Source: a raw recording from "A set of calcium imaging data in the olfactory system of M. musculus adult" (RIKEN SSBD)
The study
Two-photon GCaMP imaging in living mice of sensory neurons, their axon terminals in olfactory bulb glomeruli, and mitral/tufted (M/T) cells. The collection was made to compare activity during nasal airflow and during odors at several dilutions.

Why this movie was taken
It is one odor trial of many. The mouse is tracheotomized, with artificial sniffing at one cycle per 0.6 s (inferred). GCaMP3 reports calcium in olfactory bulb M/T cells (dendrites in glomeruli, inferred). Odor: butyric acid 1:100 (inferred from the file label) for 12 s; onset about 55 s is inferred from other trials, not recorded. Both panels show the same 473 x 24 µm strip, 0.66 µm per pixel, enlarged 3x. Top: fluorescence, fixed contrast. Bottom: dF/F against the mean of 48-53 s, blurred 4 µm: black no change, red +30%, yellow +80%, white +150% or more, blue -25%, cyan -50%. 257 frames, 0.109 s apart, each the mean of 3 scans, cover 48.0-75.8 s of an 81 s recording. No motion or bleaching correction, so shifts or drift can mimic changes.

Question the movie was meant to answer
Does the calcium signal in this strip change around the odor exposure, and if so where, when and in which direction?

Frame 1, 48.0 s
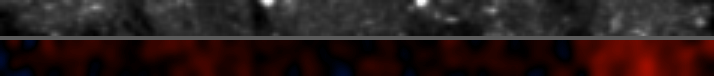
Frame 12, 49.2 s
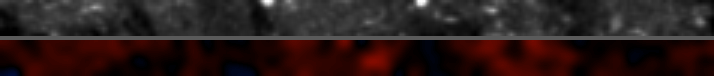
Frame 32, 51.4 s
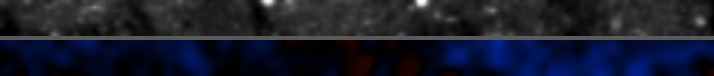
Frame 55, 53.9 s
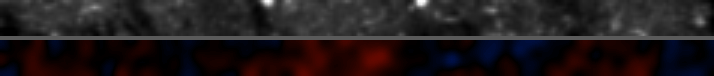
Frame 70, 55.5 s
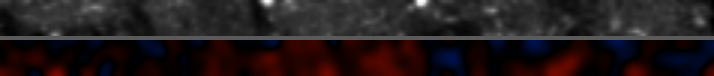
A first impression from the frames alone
Tissue that followed plain air before odor is the tissue that falls below baseline after it, and by more than the depth of the earlier sniff troughs. Seen: before odor these two patches dipped about 5-9% at each sniff. From 67.4-68.6 s both went below baseline, reaching about 10-14% with much weaker ripple, while the central patch, which hardly followed air, lost only a few percent. The pre-odor air patches and the post-odor deficits share borders, and the notes give a correlation of about -0.9 in four trials. New point: the later level lies below the earlier troughs, so losing only the phasic pulses cannot explain it. Inference: odor removed a steady air-driven component that GCaMP3 smoothing hid in the baseline, or it added inhibition. Possible causes are receptor-neuron adaptation that also reduces mechanical responses (one transduction cascade for both), presynaptic inhibition, or lasting interneuron inhibition. If the cause is cross-adaptation, a strong odor would briefly silence the airflow signal in those channels.

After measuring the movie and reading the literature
Air-following patches go quiet after strong odor
In one strip of one mouse's olfactory bulb, the two patches whose calcium signal pulsed most with each sniff of plain air sat below their starting level, with much weaker pulses, for about eight seconds after a strong odor in four of four trials, for a reason these movies cannot settle.

First, what could not be tested: no blank-valve trial, sniff pause, terminal imaging, flow record or inert marker is available, so the cause is open.

Seen: before odor, two patches of this mitral/tufted strip, A and D, pulse most with each sniff of plain air. Butyric acid raises all patches. A adapts back to about its starting level while pulsing with each odorous sniff (level 0.02, ripple 0.030, four-trial means). When odor ends, A falls within about half a second and stays near -0.10 in 4 of 4 trials, below its mean former trough in every late frame. D's post mean is below its mean trough in 4 of 4, but often not below its deepest one, and trial 13 is marginal. C ends at -2% to 0. The pre-odor ripple map of one trial predicts the deficits of the others (r -0.79 to -0.88).

The reader's key inference needs correcting. A slow indicator sniffed every 0.6 s never reaches its floor between sniffs: pulses build a plateau and the trough stands on it. The pre-odor waveform puts A's no-drive floor at or below the observed level in 2 of 4 trials for a decay of 0.2 s, and in 4 of 4 for 0.25 s. Neither a separate tonic component nor inhibition is required. Both remain possible: for 0.15 s the argument fails in 4 of 4, some ripple survives, and A's ripple doubles later without its level rising.

Why the drive fell is less clear. Just after odor the ripple ratio is lowest in A (0.14-0.22), then D (0.25-0.41), then E (0.50-0.82), in 4 of 4. By 72-76 s the fraction lost is similar in A, C, D and E. Thus the absolute loss is largest where air drive was largest, but proportional loss is not confined there, and a general weakening of flow after the odor valve closes is not excluded. B's continued ripple shows only that sniffing went on.

Averaging three scans and the 4 µm blur shrink the ripple and smooth the borders; blur helps the within-patch correlations. The baseline is 48-53 s and detector offset is not removed, so true percentages are larger. Pre-odor drift reaches -0.03 in D, so part of its deficit could be drift; A's drift is at most -0.014. None of this explains A's repeated fall at odor end.

Nearest opened paper: post-odor habituation of M/T glomeruli with a peripheral site. What I did not find in print is its link to the plain-air rhythm. With one cascade for odor and mechanical stimuli, cross-adaptation is a fair hypothesis; bulbar adaptation fits too. The likely source paper was not readable. The claim covers two patches, one field, one animal, one odor, four trials.

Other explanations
(1) Weaker nasal airflow after odor (pump or valve change). For: at 72-76 s the ripple is cut to 0.29-0.61 in all of A, C, D and E, nearly the same fraction everywhere, which a global flow change would give. Against: early ratios differ, A below D below E in 4 of 4; A and D then regain ripple while C declines in 4 of 4; B's ripple exceeds its pre-odor value, so sniffing continues (but B may still carry residual odor, so flow strength is not proven). About 15%. My earlier dismissal of this was too strong.
(2) Active inhibition of mitral/tufted dendrites added to lost pulses. For: A's ripple partly returns without its level; a remainder exists if tau is 0.2 s or less. Against: size is already reached by lost pulses for tau of about 0.25-0.3 s. About 30% as a sizeable contributor.
(3) Presynaptic inhibition of receptor terminals: would remove ripple and plateau together; not separable from receptor adaptation here. About 20%.
(4) Loss of a separate tonic component, as the reader proposed: possible, not required. About 25% as a measurable part.
(5) The pre-odor ripple is trace odor, not mechanical, making this ordinary self-adaptation. Against: A has the weakest odor response (peak about 0.4 versus 0.7-1.1) but one of the two largest air ripples. Not excluded, about 20%.
(6) Focus, motion, bleaching, hemodynamics or display. Shifts are at most 0.17 real pixel, C loses 0-2%, borders are sharp, 4 of 4 trials. No red channel, so not fully excluded; about 5-8%.
These percentages overlap, since several causes can act together.

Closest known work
NEAREST, opened: PMC4585128. 30 s of odor reduces later odor responses of mitral/tufted glomeruli for minutes; nerve-shock responses are unchanged, so the site is peripheral. Same: post-odor loss of drive in M/T glomeruli. Left as new here: the plain-air sniff response is what falls, and its pre-odor map predicts the below-baseline level.
PMC8474650 (opened): M/T output adapts more than receptor input; 438 of 500 output glomerular measurements return to baseline after odor and a few show suppression. Favours a bulbar part; in the passages read, no link to airflow.
PMC7198493 (opened): receptor neurons use a common cascade for odor and mechanical stimuli; mechanical puffs silence OMP-knockout neurons. Not odor followed by loss of airflow response in the bulb.
PMC13116878 (opened): basal glomerular calcium falls when a nostril is plugged, so a steady airflow-dependent level exists. Its test of long isoamyl acetate gave no significant group effect (p = 0.13), on a scale of minutes.
PMC7378796, PMC12506969, PMC8275716: opened, passages only; no post-odor deficit tied to airflow seen.
Not in the open collection: PMC6666444, PMC6596515, PMC4299258.

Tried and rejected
Gray-panel dF/F for amplitudes: rejected, because the display black level exaggerates deficits to 20-30%.
Motion or focus as cause: tested, not supported.
Odor-response size and brightness as cause of the map match: partial r stays -0.82 to -0.91.
Selective loss of ripple in A and D only: rejected for late frames, where C and E lose a similar fraction.
Offset fit for A in trial 13 failed (tau 2.74 s) and was not used.
A's ripple phase looked 20-57 degrees later during odor; frequency error allows about 20 degrees, so not claimed.
Published in vivo GCaMP3 decay time could not be searched; tau rests on the movies.
The floor bound takes a minimum over a noisy waveform, which biases it somewhat toward deeper floors.

